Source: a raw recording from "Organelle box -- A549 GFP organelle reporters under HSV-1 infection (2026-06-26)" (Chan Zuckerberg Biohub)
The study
Live A549 human lung adenocarcinoma cells, each well carrying one GFP-tagged organelle marker, are left uninfected or given mCherry-tagged herpes simplex virus 1 (HSV-1) at MOI 3 and imaged every 3 h. For this marker there are 32 infected fields (wells B6, C6) and 9 uninfected control fields (well A6).

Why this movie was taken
It is one of many fields in a survey of organelle reporters with and without virus, not chosen for what it shows. This is a virus-treated well. Top left: GFP-tagged CLTA, a marker for clathrin-coated vesicles. Top right: label-free phase reconstructed from brightfield, one plane. Bottom left: the virus's mCherry, which fills infected cells, one plane. Bottom right: Hoechst (DNA), one plane. 0.352 µm per pixel; spinning-disk confocal; 7 frames at 0, 3, 6, 9, 12, 15 and 18 h after virus was added. GFP is a maximum projection that may not span the cells' whole depth. Fluorescence is shown at reduced size with fixed contrast and gamma 0.7; the brightest parts can saturate. Bleaching, drift and focus are uncorrected. Cells can move, divide or detach unseen between frames, and fields of one well may overlap.

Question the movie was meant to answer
Do the clathrin reporter, cell shape, viral mCherry signal and nuclear DNA stain change over 18 h after virus is added, and if so when and in which cells?

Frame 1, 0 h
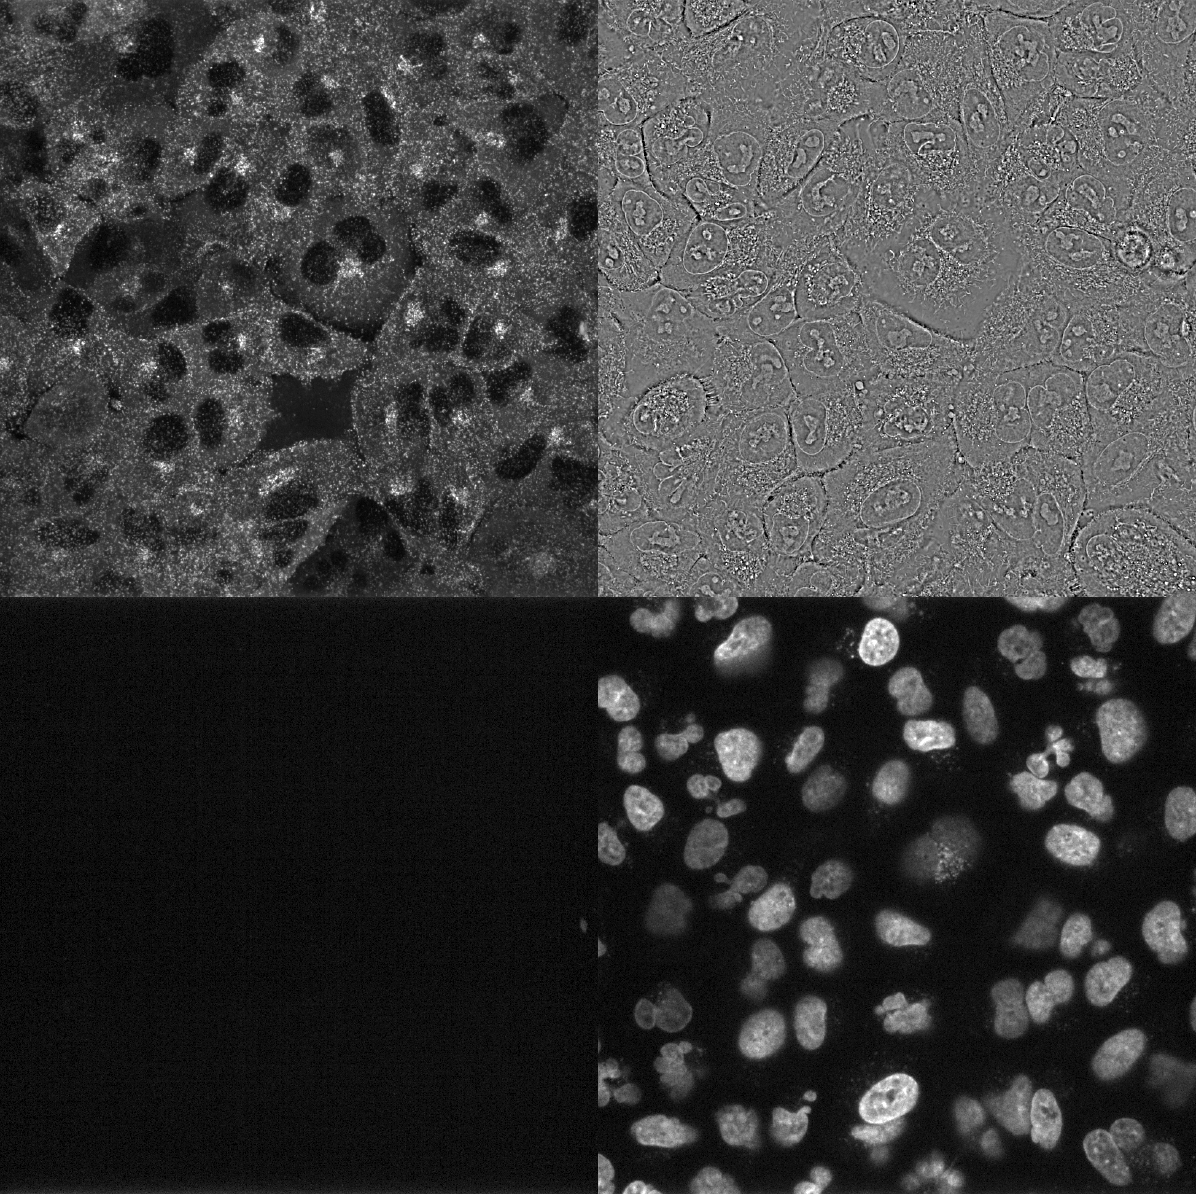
These A549 lung cells form a nearly closed epithelial sheet, and the movie asks how HSV-1 alters their clathrin traffic, shape and nuclei. Clathrin light chain A (CLTA) belongs to the coats that bud vesicles from the plasma membrane during endocytosis and from the trans-Golgi network and endosomes during sorting. Here the cells show both pools: fine puncta scattered across the cell, and denser clusters beside many nuclei, probably the Golgi and endosomal region. Reporter level varies: one apparent gap in the CLTA layer holds a nucleus and granular cytoplasm, so it is probably a cell with little or no reporter.

HSV-1 is known to deliver its DNA to the nucleus, express genes in a cascade, replicate in nuclear compartments and assemble its envelope on cytoplasmic membranes. mCherry should therefore report viral gene expression rather than entry.

At 0 h the cells show no clear mCherry, as expected before expression. Most are spread flat, with distinct nucleoli; a couple of small rounded bodies near one edge may be dying or dividing cells. Many nuclei are already lobed or accompanied by small DNA-containing fragments, as if from earlier faulty divisions, so irregular nuclei alone cannot later be taken as a viral effect.

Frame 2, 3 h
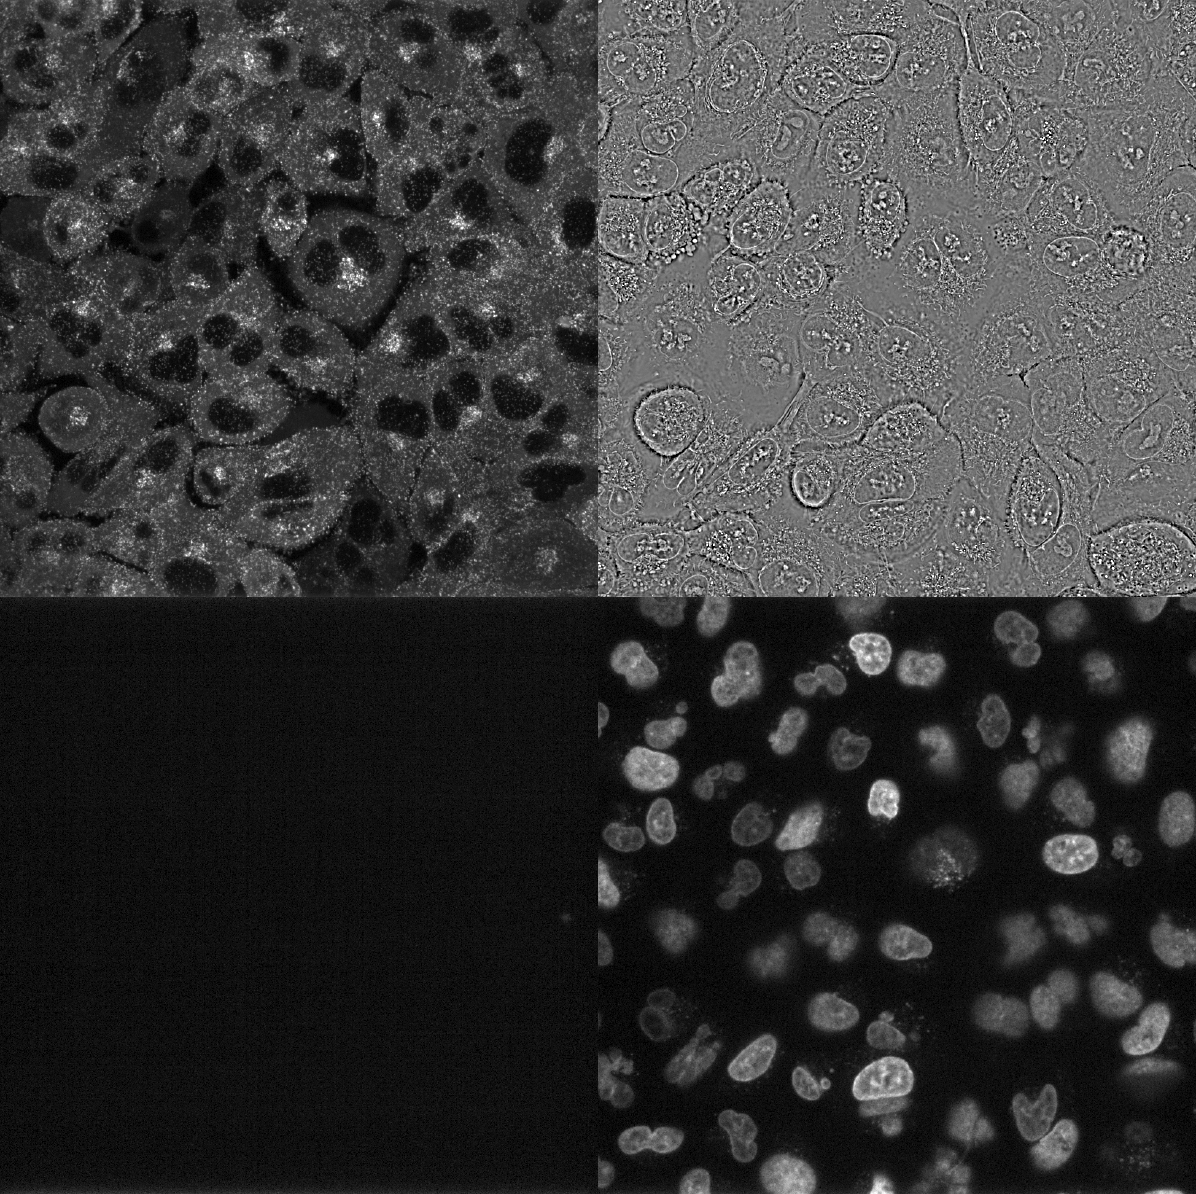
The epithelial sheet is loosening before any viral mCherry is visible: many cells have pulled in their margins, opening dark clefts in the CLTA layer, notably around the large binucleate cell near the centre. Several cells now have thick, sharp phase outlines, as if they are rounder and taller, and one small group carries bubble-like surface blebs. This suggests weaker adhesion or stronger actomyosin contraction. Uninfected fields do the opposite over the same 3 h, spreading into their gaps, so the retraction probably belongs to the virus treatment. The controls began less crowded, however, and stress from adding the inoculum remains possible.

CLTA looks slightly dimmer and its puncta a little sparser, while the clusters beside nuclei stand out more. Uninfected cells dim by a similar amount at this time, so this is no evidence that infection is removing peripheral clathrin coats.

A few nuclei show a clearer DNA-stained rim around a fainter interior. Early chromatin reorganisation is possible, but so few nuclei are affected that a focus change could explain it. The absence of mCherry does not rule out viral entry or early gene expression below detection.

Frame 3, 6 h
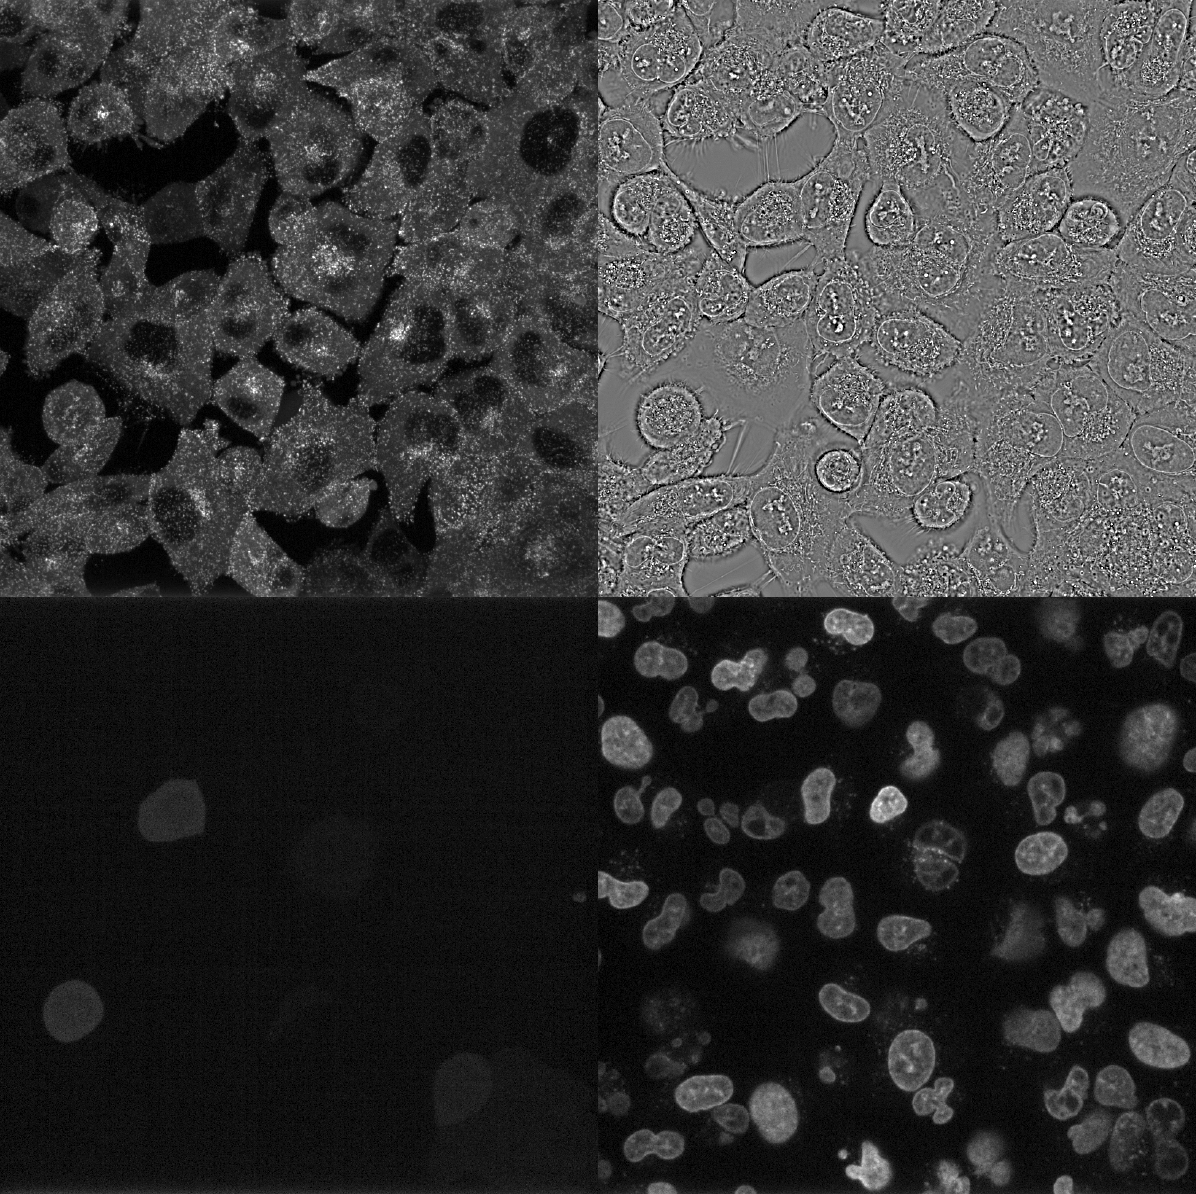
HSV-1 gene expression has now become detectable in a few cells: mCherry fills the round cell already seen at 3 h, a cell with little CLTA signal, and a compact cell near the lower edge, and is just visible in the large binucleate cell and in the reporter-negative cell that filled the apparent CLTA gap at 0 h. Faint, even mCherry also spans a flat many-nucleus patch beside the compact cell. A domed cell there already had several nuclei at 0 h, but the patch now extends past its former border with no boundary visible, so early fusion with neighbours is likely. Uneven onset elsewhere probably reflects viral dose or infection progress.

The binucleate cell's paired nuclei show faint interiors and distinct DNA rims, and the CLTA-low cell's nucleus has dark hollows, as if viral replication compartments were displacing chromatin. About a fifth of mCherry-negative nuclei also look rimmed, against almost none in uninfected fields, so nuclear infection may run ahead of detectable mCherry.

The sheet has retracted further, leaving cell-free gaps crossed by thin retraction fibres, which show cells pulling in while still anchored. Many retracting cells lack visible mCherry, while uninfected sheets keep closing.

CLTA puncta are again prominent across cells and over nuclei, so the slight dip at 3 h was not sustained. Taller cells or a shifted projection probably contribute.

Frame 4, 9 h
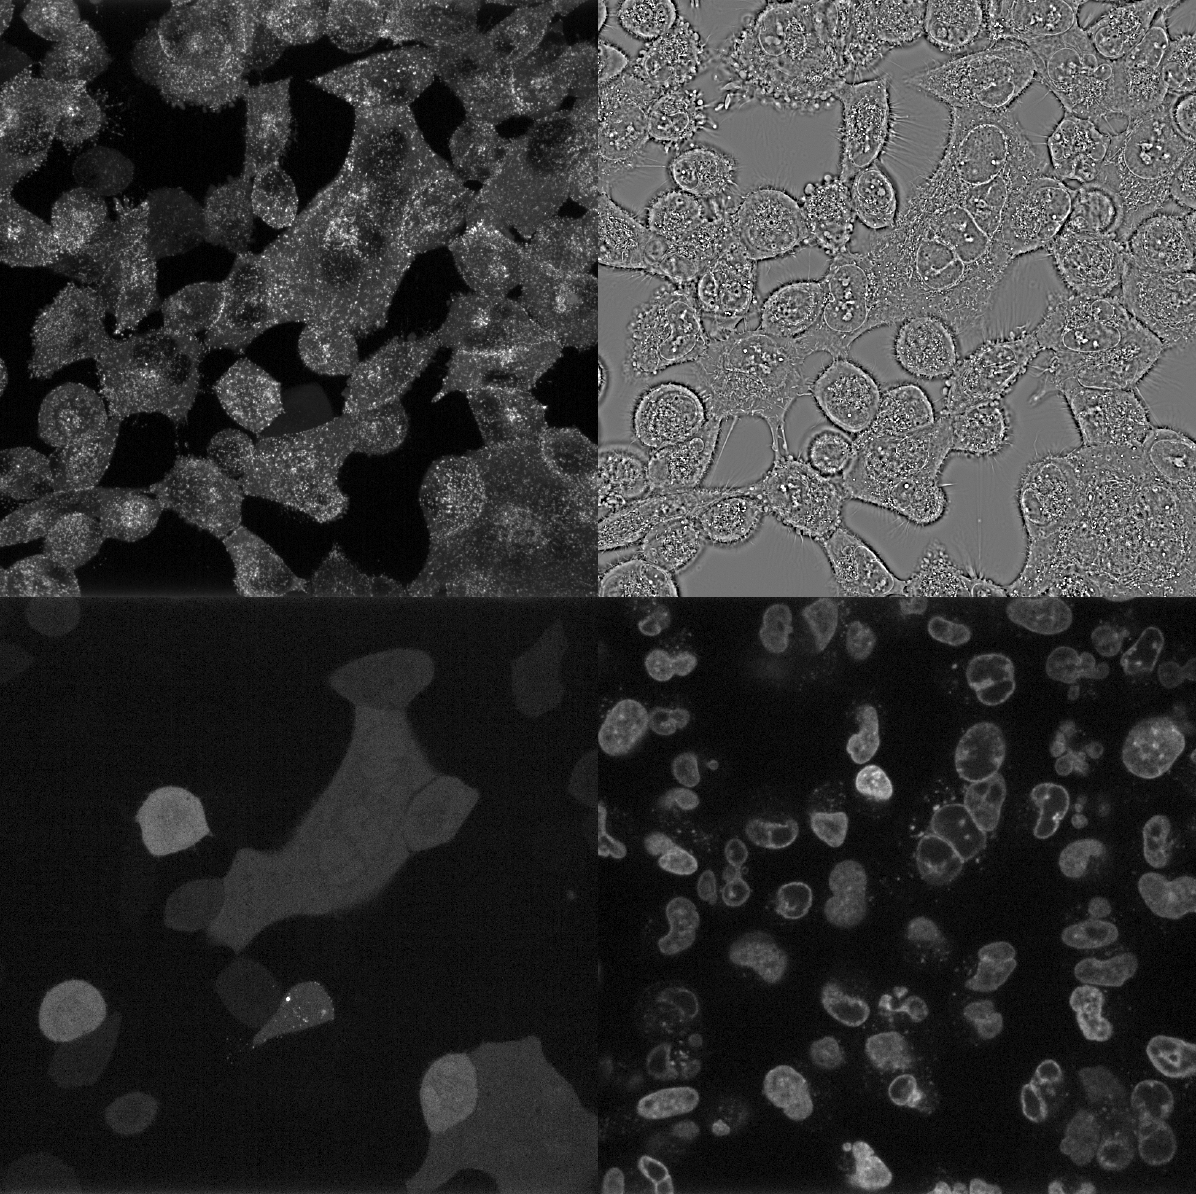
Viral gene expression has accelerated: mCherry has brightened in the early positives and appeared in many more cells. Nuclear remodelling now tracks it. Most clearly mCherry-positive cells, including the CLTA-low cell and the binucleate cell, have nuclei with dark interiors and thin DNA rims, at about twice the frequency of mCherry-negative cells, and uninfected nuclei almost never do. This strengthens the case that growing viral replication compartments are pushing host chromatin outward, as described for HSV-1 [PMC6832731]. Focus alone would not favour infected cells.

The binucleate cell now lies within one elongated territory of even mCherry that holds about five nuclei, four crowded together and one apart, with no clear borders between them. The separate nucleus still has diffuse DNA, as if its cell had joined late. Cell fusion by viral glycoproteins is plausible, though neither the fusion itself nor closely apposed membranes can be resolved at 3 h intervals. The flat, many-nucleus patch near the lower edge has brightened evenly throughout, as one shared cytoplasm would.

In the wedge-shaped, reporter-negative cell, bright mCherry puncta have appeared.

Elsewhere the sheet breaks into rounded cells and islands trailing retraction fibres, including cells without clear mCherry. CLTA puncta persist in infected cells, including the shared territory, so clathrin structures have not been lost wholesale.

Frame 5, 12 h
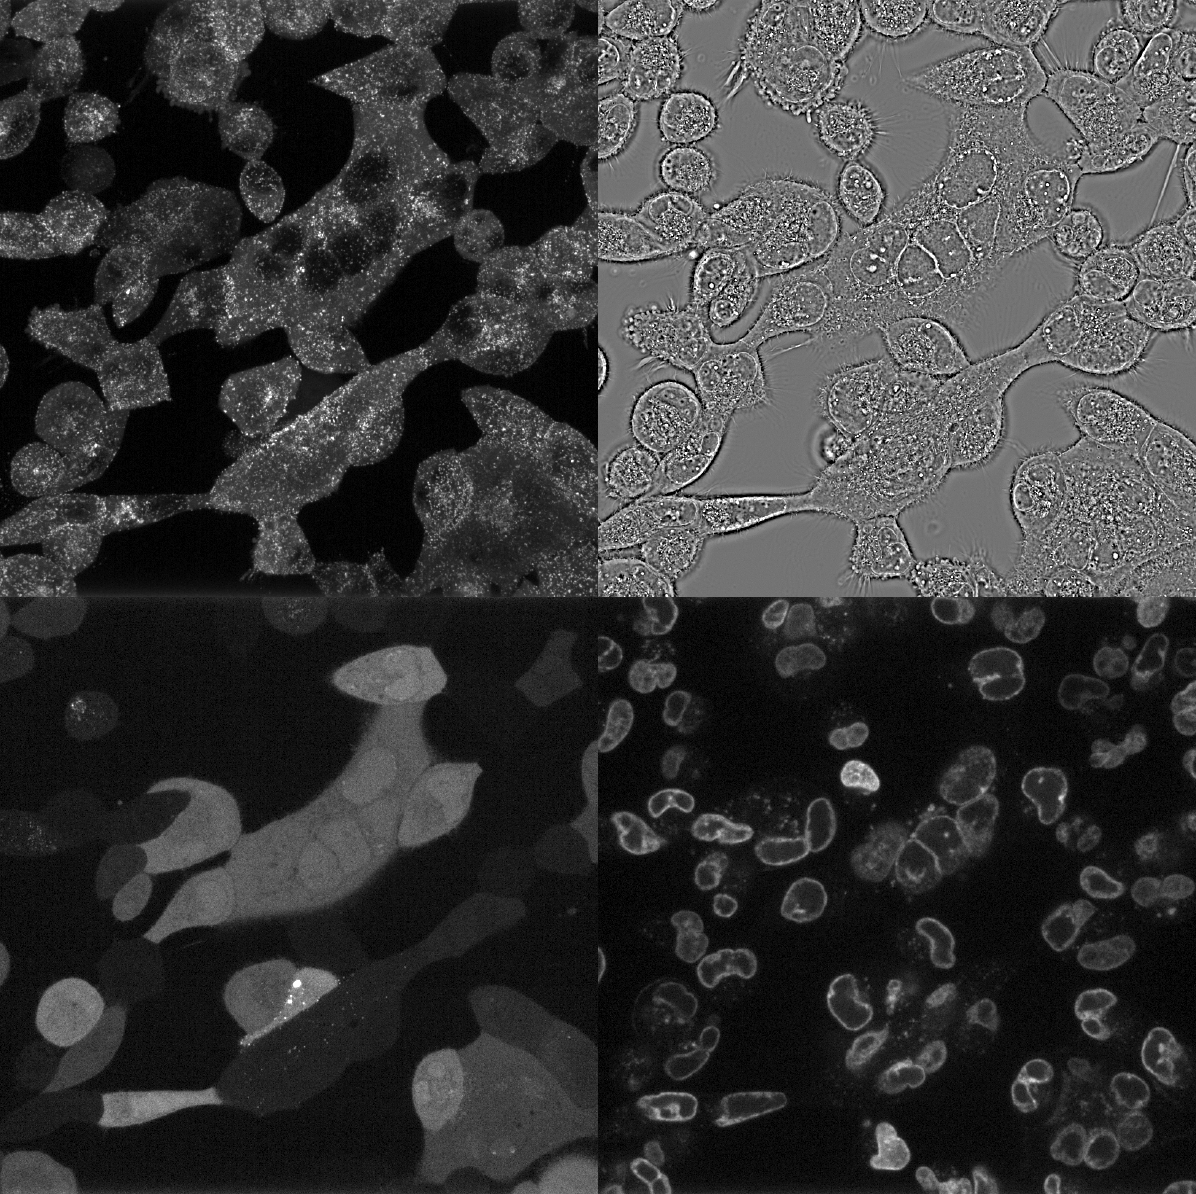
Cell fusion is now a stronger explanation for the many-nucleus territories. The CLTA-low cell, small and mCherry-bright at 9 h, appears to be replaced by a body nearly twice its area with two rimmed nuclei and about twice the density of CLTA puncta. Its mCherry has fallen slightly while the round early positive brightened by nearly a third. That dilution fits mixing with a CLTA-positive, mCherry-poor neighbour, probably driven by viral glycoproteins. Below the central syncytium, several formerly distinct cells now share one elongated outline and faint, even mCherry, probably another fusion. Borders persist beside the central syncytium, where adjoining cells keep different mCherry levels. The reporter-negative wedge-shaped cell also stays free of CLTA beside CLTA-positive neighbours, so it has not fused with them.

Viral expression keeps rising: mCherry has roughly doubled in the central syncytium, notably over its five nuclei, and spread to more cells. DNA rims around dark interiors are more common, consistent with advancing chromatin displacement.

In that syncytium, the dense CLTA cluster near the nuclei has given way to scattered puncta with dark nuclear shadows. HSV-1 is known to fragment the Golgi in other cells [PMC5572415], so its clathrin pool may be dispersing, although fusion or a shifted projection could contribute.

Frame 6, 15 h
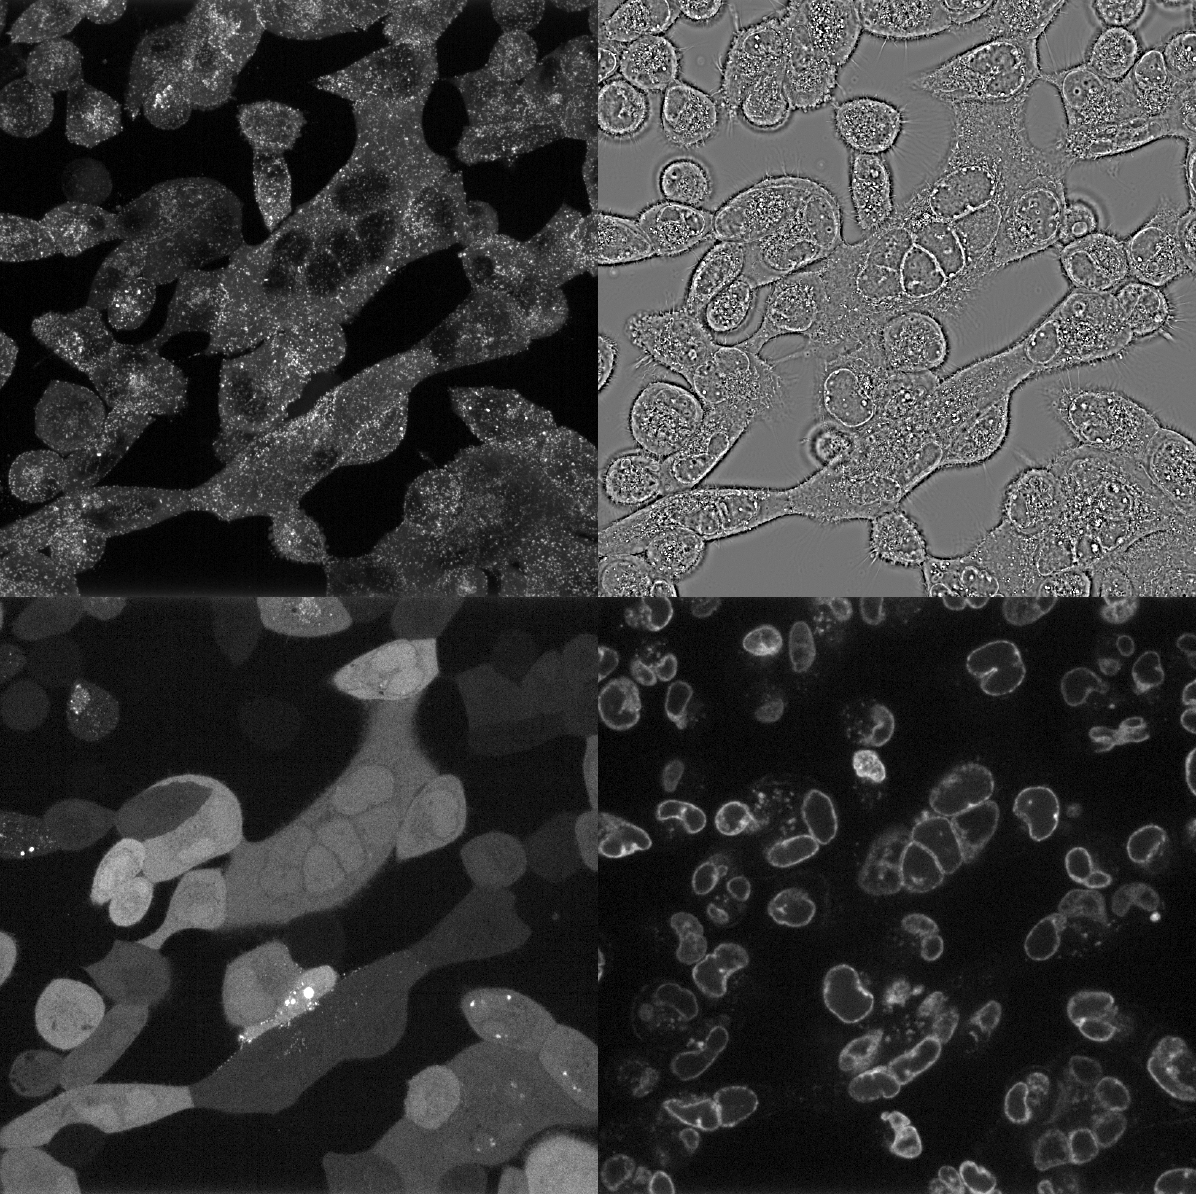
Cell fusion continues while viral gene expression rises. Near the lower left, a spindle-shaped cell that was bright in mCherry at 12 h met a dim neighbour at a sharp border; one nearly even bright cytoplasm now holds both rimmed nuclei. Their mCherry contrast was at least sixfold, so mixing explains this better than matched expression, and the dense CLTA patch at their former junction has scattered. In the upper-right group, a moderately positive cell and an almost dark neighbour now share one level, probably another fusion, while a dimmer cell along its lower side keeps a border.

mCherry has climbed sharply in the small cells beside the crescent-shaped cell, and other formerly dark cells have become faintly positive, suggesting slower primary infections or spread from neighbours. The central syncytium gained little, and its sharp mCherry borders with adjoining cells show that contact alone does not make cells fuse.

Many nuclei now look rounder and hollow, with crisp DNA rims, notably in the central syncytium, as expected if replication compartments keep expanding.

Bright mCherry puncta have multiplied in the wedge-shaped cell against the elongated syncytium and in two cells beside the lower many-nucleus patch. These could be protein aggregates or mCherry accumulated in lysosomes; viral particles cannot be inferred.

Retraction has largely slowed, and most infected cells remain attached. CLTA puncta persist, and some cells keep dense clusters, so any dispersal of the Golgi-associated pool is not uniform.

